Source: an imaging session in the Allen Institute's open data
# Waiting, licking and drinking in motor cortex, while noise moves the spout

In the upper layers of one mouse's motor cortex, a drop of water rearranged activity for about three seconds. Five of 25 cells rose, six fell, and the average hardly moved. One cell that stayed active through the wait dropped by nearly a third, and did so on 79 of 81 rewards. Another answered the arrival of water but ignored licks at a dry spout.

The mouse was supposed to earn that water by raising the activity of one chosen neuron. In practice the neurons were so dim that random flicker in their light could have delivered the spout roughly four fifths as often as the mouse did. The session therefore shows a circuit that clearly registers action and outcome, while the outcome depended only loosely on the cell meant to cause it. No clear learning followed.

## The circuit and the task

Layer 2/3 of primary motor cortex is a network of excitatory pyramidal cells and local inhibitory neurons. It combines sensory and frontal input and drives the deeper cells that project to the brainstem and spinal cord. A brain–computer interface tests how flexible this network is, by making reward depend on one cell's activity.

The mouse, a female of five and a half months, sat head-fixed in a tube. Her neurons carried the red calcium indicator jRGECO1a under the Thy1 promoter, which labels mainly pyramidal cells (Dana and colleagues, 2018, PMC6181368). Twenty-five hand-picked cells, 125 micrometres deep, were imaged about 19 times a second for 39 minutes. She had also been injected to label noradrenaline axons from the locus coeruleus with a green indicator, but no usable axon signal was available. The laser was set to 920 nanometres, which suits the green indicator. Dana and colleagues used 1,040–1,100 for the red one, and this mismatch probably helps explain why the cells were dim.

Each trial began with a sound and a spout out of reach. When the control cell's brightness exceeded a threshold, the spout could step closer, and the brighter the cell, the faster it stepped. Nine steps within ten seconds armed the spout, and the next lick released water. Four cells took turns as the control cell over seven blocks, giving 196 trials and 81 rewards. The mouse's earlier training is unknown.

The tongue could reach the spout from about the fifth step, so the mouse often licked before water was available. These dry licks make it possible to separate licking from reward, although licks that missed the spout went unrecorded. Responses below are percentages of a cell's baseline brightness, usually compared with the period one to four seconds before the event. They reflect firing indirectly. Four cells with distinct behaviour are given nicknames; each is a single example and not an established cell type.

## Water brings a brief shared rise, then divides the cells

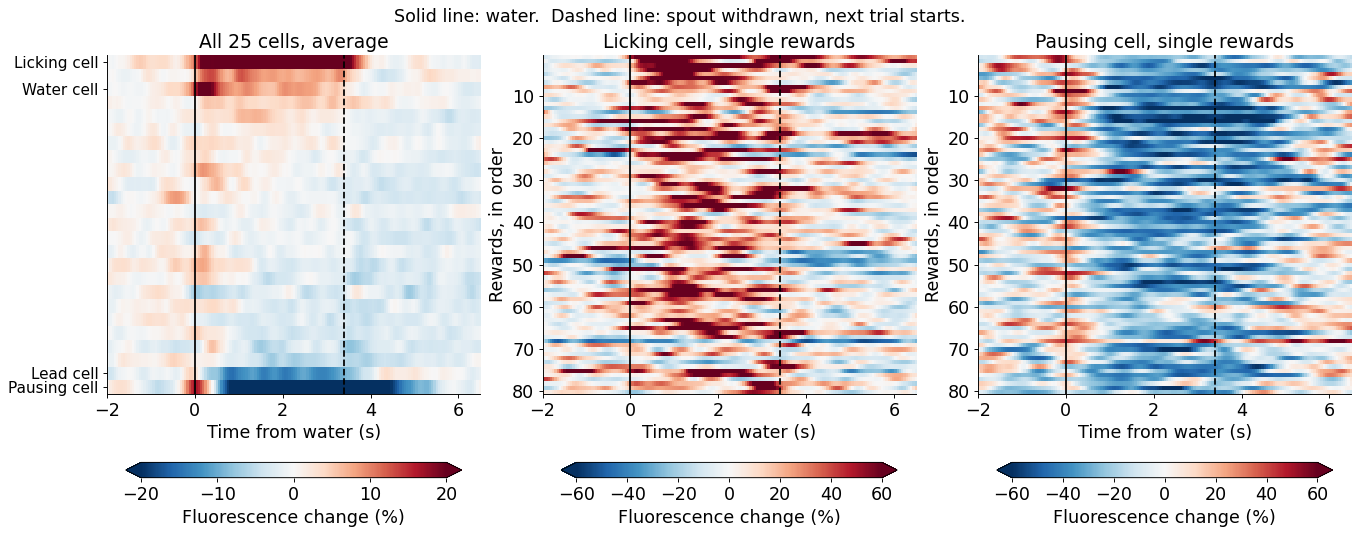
Twenty of the 25 cells changed after water by more than they did at shuffled times. The change had two phases. In the first 0.6 seconds, 14 cells brightened and one dimmed, for an average rise of 3.7%. Much of this early rise may belong to the surrounding mesh of axons and dendrites, whose light mixes with that of the cell bodies. A nearly silent cell brightened by 4% too, and only five cells rose significantly more than the rest.

From one to three seconds after water, the cells parted ways. Five stayed up and six went down, while the average change was just −0.5%. The "licking cell" rose by 30%. The "pausing cell" fell by 31%, and the "lead cell" fell by 12%. The pattern across cells was nearly the same for the first and second halves of the rewards (correlation 0.96), although the control cell changed several times along the way.

The pausing cell is the most striking. A calcium indicator can show a fall only if there was activity to lose, so this cell must have been active through much of the wait. It was also the busiest cell in the sample, with about 11 detectable calcium peaks a minute against a median of two. Its pause weakened somewhat, from 38% in the first third of rewards to 26% in the last.

Licking shifted the brain by about half a micrometre, which could mimic such changes. But the pause was as deep on the stillest third of rewards as on the rest (32% against 30%). Shifts of that size during waiting predicted a fall of under 3% in the pausing cell and a rise of about 4% in the licking cell. The licking cell did respond more when the brain moved more, so its size is less secure. Even with everything that covaried with movement discounted, seven of the eleven sustained responses remained, including these two at about 60–65% of their size.

The likely explanation is that waiting and drinking recruit different sets of pyramidal cells. The pausing cell might serve a posture or a readiness that the mouse drops when she drinks. Its pause could come from local inhibition or from lost excitation, and calcium cannot tell these apart.

## Three cells mark the start of a lick bout in order

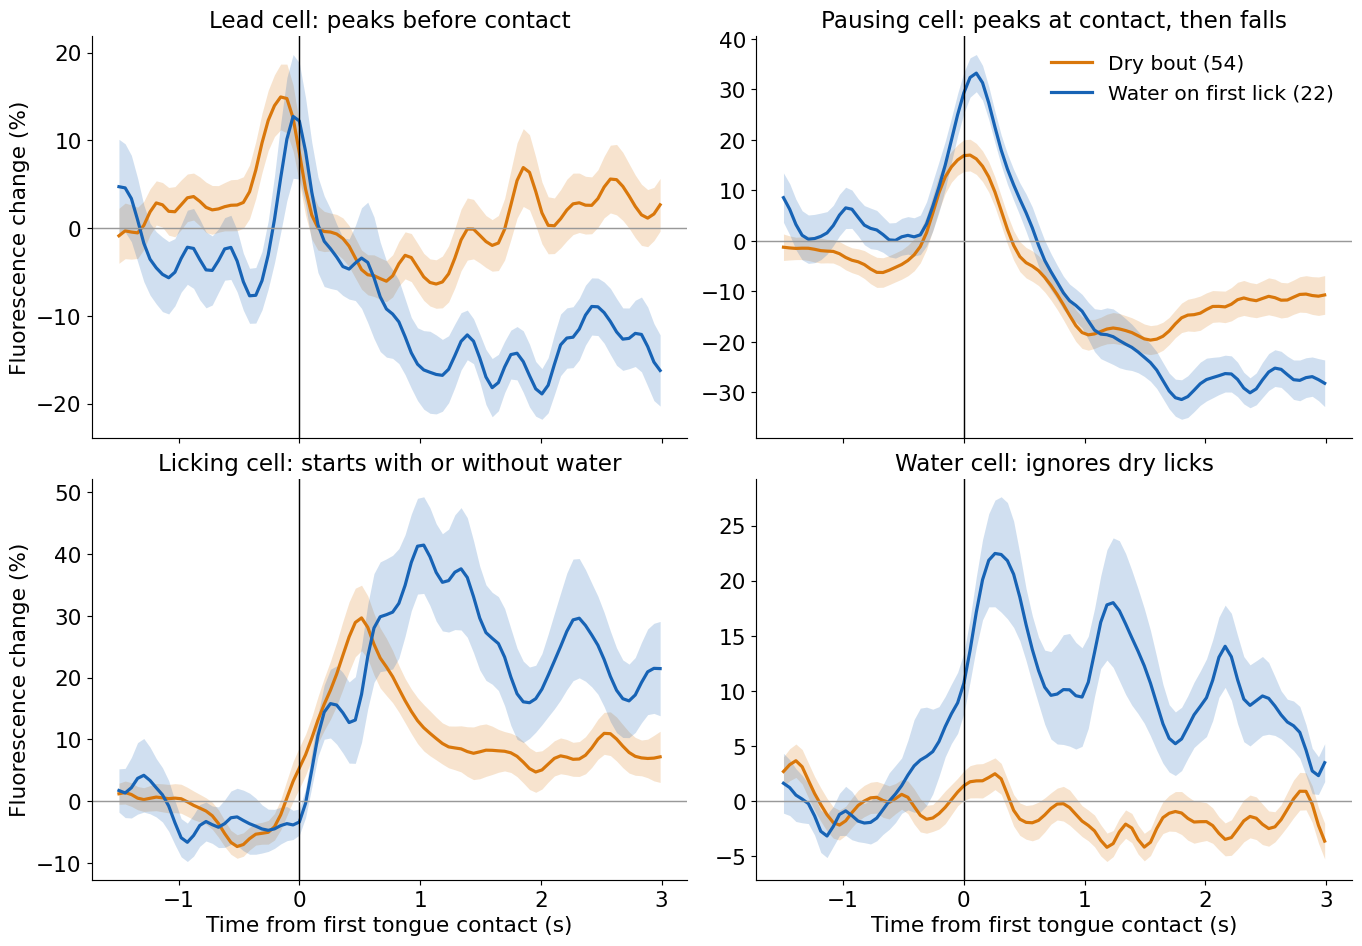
Averaged across 121 bouts of licking, the lead cell peaked 0.1 seconds before the tongue first touched the spout. The pausing cell gave a brief burst that peaked 0.1 seconds after contact, and then began its fall. The licking cell peaked last, at about half a second in dry bouts and one second when the first lick brought water. The traces above show averages with their standard errors.

The sequence did not need water, since it also appeared in the 54 dry bouts. Nor was it simply a response to the moving spout. Three quarters of bouts followed closely on a step, but all three cells still responded in 14 bouts with no recent step.

Water determined how long the resulting state lasted. The mouse made about six licks in the first two seconds of a dry bout and about twelve after a reward. One to three seconds into a dry bout, the licking cell was up by only 8% and the pausing cell down by 15%, against 30% and 31% with water. Much of the sustained response to reward may thus be a response to sustained licking.

The pausing cell shows why one label per neuron can mislead: it is excited as licking starts and suppressed as licking continues. A plausible reading is that one input announces the start of the action and another maintains it, suppressing the cells that began it. The lead cell's head start does not make it a command neuron, however. The jaw and tongue begin moving before contact, and only contact was timed.

## One cell responds to water and not to dry licking

The "water cell" rose by 20% in the first 0.6 seconds after a reward, peaking at about 0.2 seconds. At the start of a dry bout it rose by less than 1%. Its response was the same, 19%, whether water came on the first lick or in the middle of ongoing licking.

Faster licking does not explain this. Among episodes with exactly four licks in that interval, the water cell rose by 15% with water and 2% without (10 and 28 episodes, p = 0.006). The licking cell made no such distinction, at 20% and 21%. The spout's arrival does not explain it either. On 18 trials the mouse waited more than 0.6 seconds before collecting her reward, and the water cell waited too: it stood 1% above baseline after arrival and 24% above after water. Its early rise in the figure comes partly from the block in which it was itself the control cell, when reward selected its bright moments. In other blocks, too, it was about 6% up in the last fifth of a second before water.

A second cell responded more when water came on the first lick than in mid-bout (23% against 6%). That could hint at surprise. But this cell did not separate wet from dry licks when their number was matched, so its role is unresolved.

Other work shows that reward rapidly activates VIP interneurons across the cortex, including motor cortex. These cells inhibit other inhibitory neurons and so can release pyramidal cells (Szadai and colleagues, 2022, PMC9683790). Such a release could produce both the brief shared rise and the water cell's burst. That is a guess. The feel of water, the click of the valve or a changed tongue movement would fit as well, especially as the spout was always nearer for wet licks than for dry ones. The cell need not encode value.

## The drinking state spills into the next trial

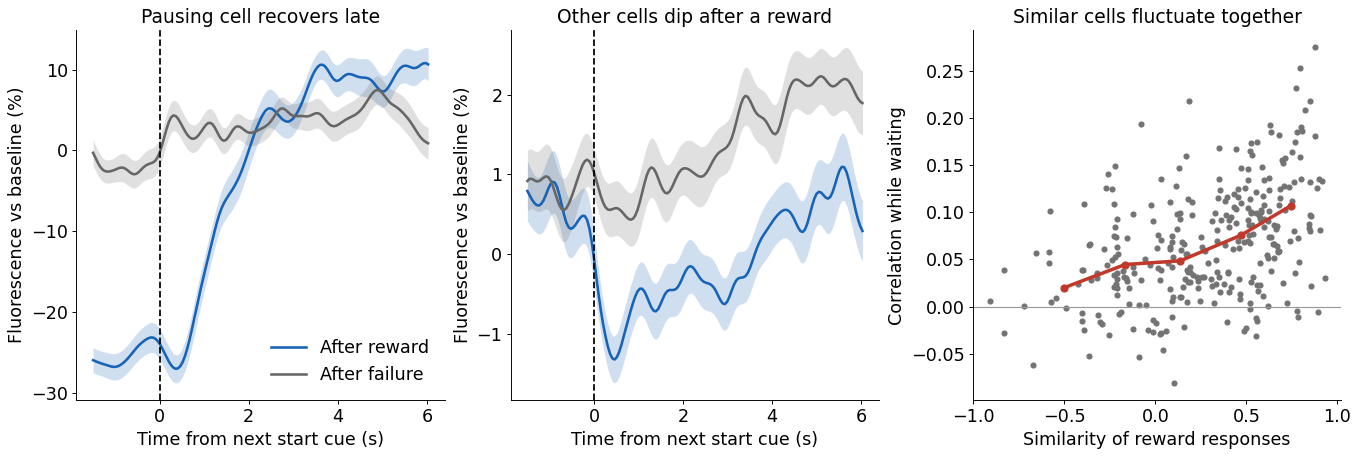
About 3.4 seconds after water, the spout withdrew and the next start cue sounded. The licking cell had lost half its elevation 0.3 seconds after the cue, and the lead cell was halfway back by 0.5 seconds. The pausing cell took 1.3 seconds to get halfway and about two seconds to recover. Because the interval was nearly fixed, withdrawal cannot be cleanly separated from the cue or from elapsed time, but the abrupt change suggests that removing the spout ends the state.

The rest of the population then dipped. Over the first three seconds of a trial, the 23 cells other than the licking and pausing cells were 1.5 percentage points dimmer after a reward than after a failure, and the gap lasted about six seconds. Twenty of them showed this direction, and the dip held within the longest block. It may reflect stillness after drinking, or a change in blood volume that dims the tissue. It had no established effect on success: in that block 26% of trials succeeded after a reward and 41% after a failure, a difference within chance (p = 0.18).

The cue itself did little. On 109 trials that followed a failure, the lead and pausing cells rose by 4–5% in the second after it, but no response was significant once all 25 cells were allowed for. These cells followed the mouse's mouth much more than the signal to begin.

A preprint on this kind of task reports activity that persists from reward until the next trial, predicts performance and marks the cells whose connections change most (bioRxiv, 2026, PMC12991118). The sustained cells here occupy the same interval, though nothing in this session shows that they prepare the next attempt.

## The opposing cells are opposed only around licking

During 17 minutes of waiting, away from recorded licks and rewards, the cells fluctuated together weakly. The median correlation between pairs, over half-second intervals, was 0.06, and 264 of 300 pairs were positive. The strongest shared pattern, a common rise and fall, held 12% of the variance, against about 5% by chance. Brain motion accounted for almost none of the pairwise correlation. Measurement noise makes these values too low, while shared background light makes them too high.

Cells with similar responses around reward also fluctuated together more while waiting (rank correlation 0.44 across pairs). But the common rise and fall, which may be largely background light, would by itself give about 0.4, because cells that carry much of it look alike in both settings. Only a weak relation remained without it (0.13, p = 0.01), a hint that similar cells share some input of their own.

The sharpest opposition vanished. The licking and pausing cells were the most negatively correlated pair over the whole session, at −0.15, yet during waiting their correlation was 0.01. The licking cell was nearly independent of all the others then, with an average correlation of 0.01. Two groups that strongly inhibit each other might be expected to seesaw at rest as well. These two cells look more like separate targets of an input that arrives with licking, though one noisy pair cannot rule out inhibition between them.

## Noise could have earned most of the water, but real bursts helped

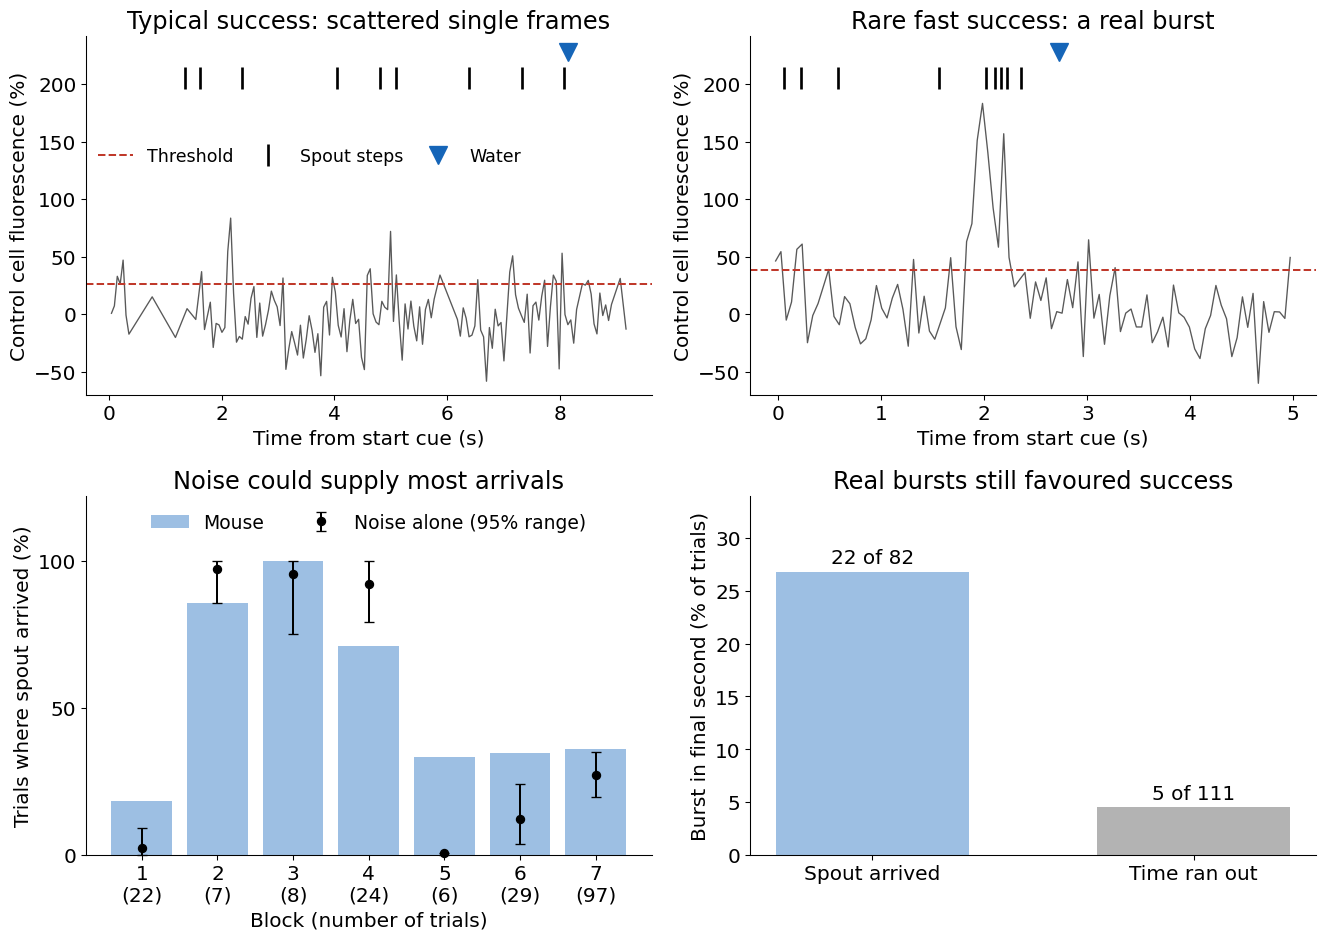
The control cells really were connected to the spout, which typically stepped about a tenth of a second after a bright frame. But their light fluctuated by about 23% from frame to frame, and this flicker made up 74–86% of their variance. Across cells its variance grew roughly in proportion to brightness, as expected when few photons are counted. The thresholds lay only 1.0 to 1.9 standard deviations of this noise above baseline.

As a result, the spout usually crept forward in isolated steps and arrived after a median of 8.0 seconds. Only 15% of steps fell within half a second of a burst, meaning a calcium transient in the control cell large enough to stand out from the noise.

A reconstruction of the spout's rule, given the real signals, reproduced the outcome of 90% of the 193 fully recorded trials. Given only each cell's slow baseline plus random noise like that measured, it delivered the spout on 67 trials, with a chance range of 58 to 76. The mouse achieved 82. Noise also gave a similar median arrival time, about eight seconds, and followed the differences between blocks (correlation 0.94). The first control cell went from 4 arrivals in 23 trials to 14 in 15 once its threshold was lowered, a jump that noise alone reproduces. The share due to noise is only a rough figure: a 2% error in baseline moves the prediction to between about 50 and 90 arrivals, and that baseline includes any steady firing.

Real activity mattered most where the threshold was high. The mouse beat the noise prediction in all four such blocks, with 51 arrivals against about 30, while falling short in one of the three easy blocks. A burst fell in the final second of 27% of arrivals but only 5% of trials that ran out of time. With the bursts taken out of the real signals, the reconstructed spout arrived 63 times instead of 82. Four trials finished in under four seconds, where noise predicts fewer than one, and each contained a clear burst of 56–151%. The cells could drive the spout, but most arrivals did not need them to.

## The control cell showed no clear learning

The last block kept one control cell and one threshold for 97 trials. Success across its thirds was 14 of 33, 9 of 32 and 12 of 32 trials. The control cell produced 2.6, 2.1 and 3.0 transients a minute, while the average for the other cells went from 2.8 to 3.0.

Two small signs point the other way. The control cell's activity during trials had the most positive trend of all 25 cells, though it was not significant (rank correlation 0.17, p = 0.09). Its baseline also faded by only 3% against a typical 8%, although several other cells faded about as little. A slight increase in firing cannot be excluded, but it brought no more water.

In the preprint above, mice carrying a green indicator improved within tens of trials, and brief bursts in the control cell produced most of the spout's travel in the last second before reward. Here that second typically held two of the nine steps.

One possible obstacle is a diluted teaching signal. For reinforcement to strengthen a pattern of activity, that pattern must precede reward more often than it precedes failure. Bursts did, but about three quarters of arrivals had none in their final second, and many were probably delivered by photon noise, which arises in the measurement and which the brain cannot repeat. One session in one mouse cannot prove this explanation, and the repeated changes of control cell may have hindered learning too. What the session does show is that this patch of cortex responded to water within a fraction of a second, even though most rewards came with no detectable burst just beforehand in the cell being trained.

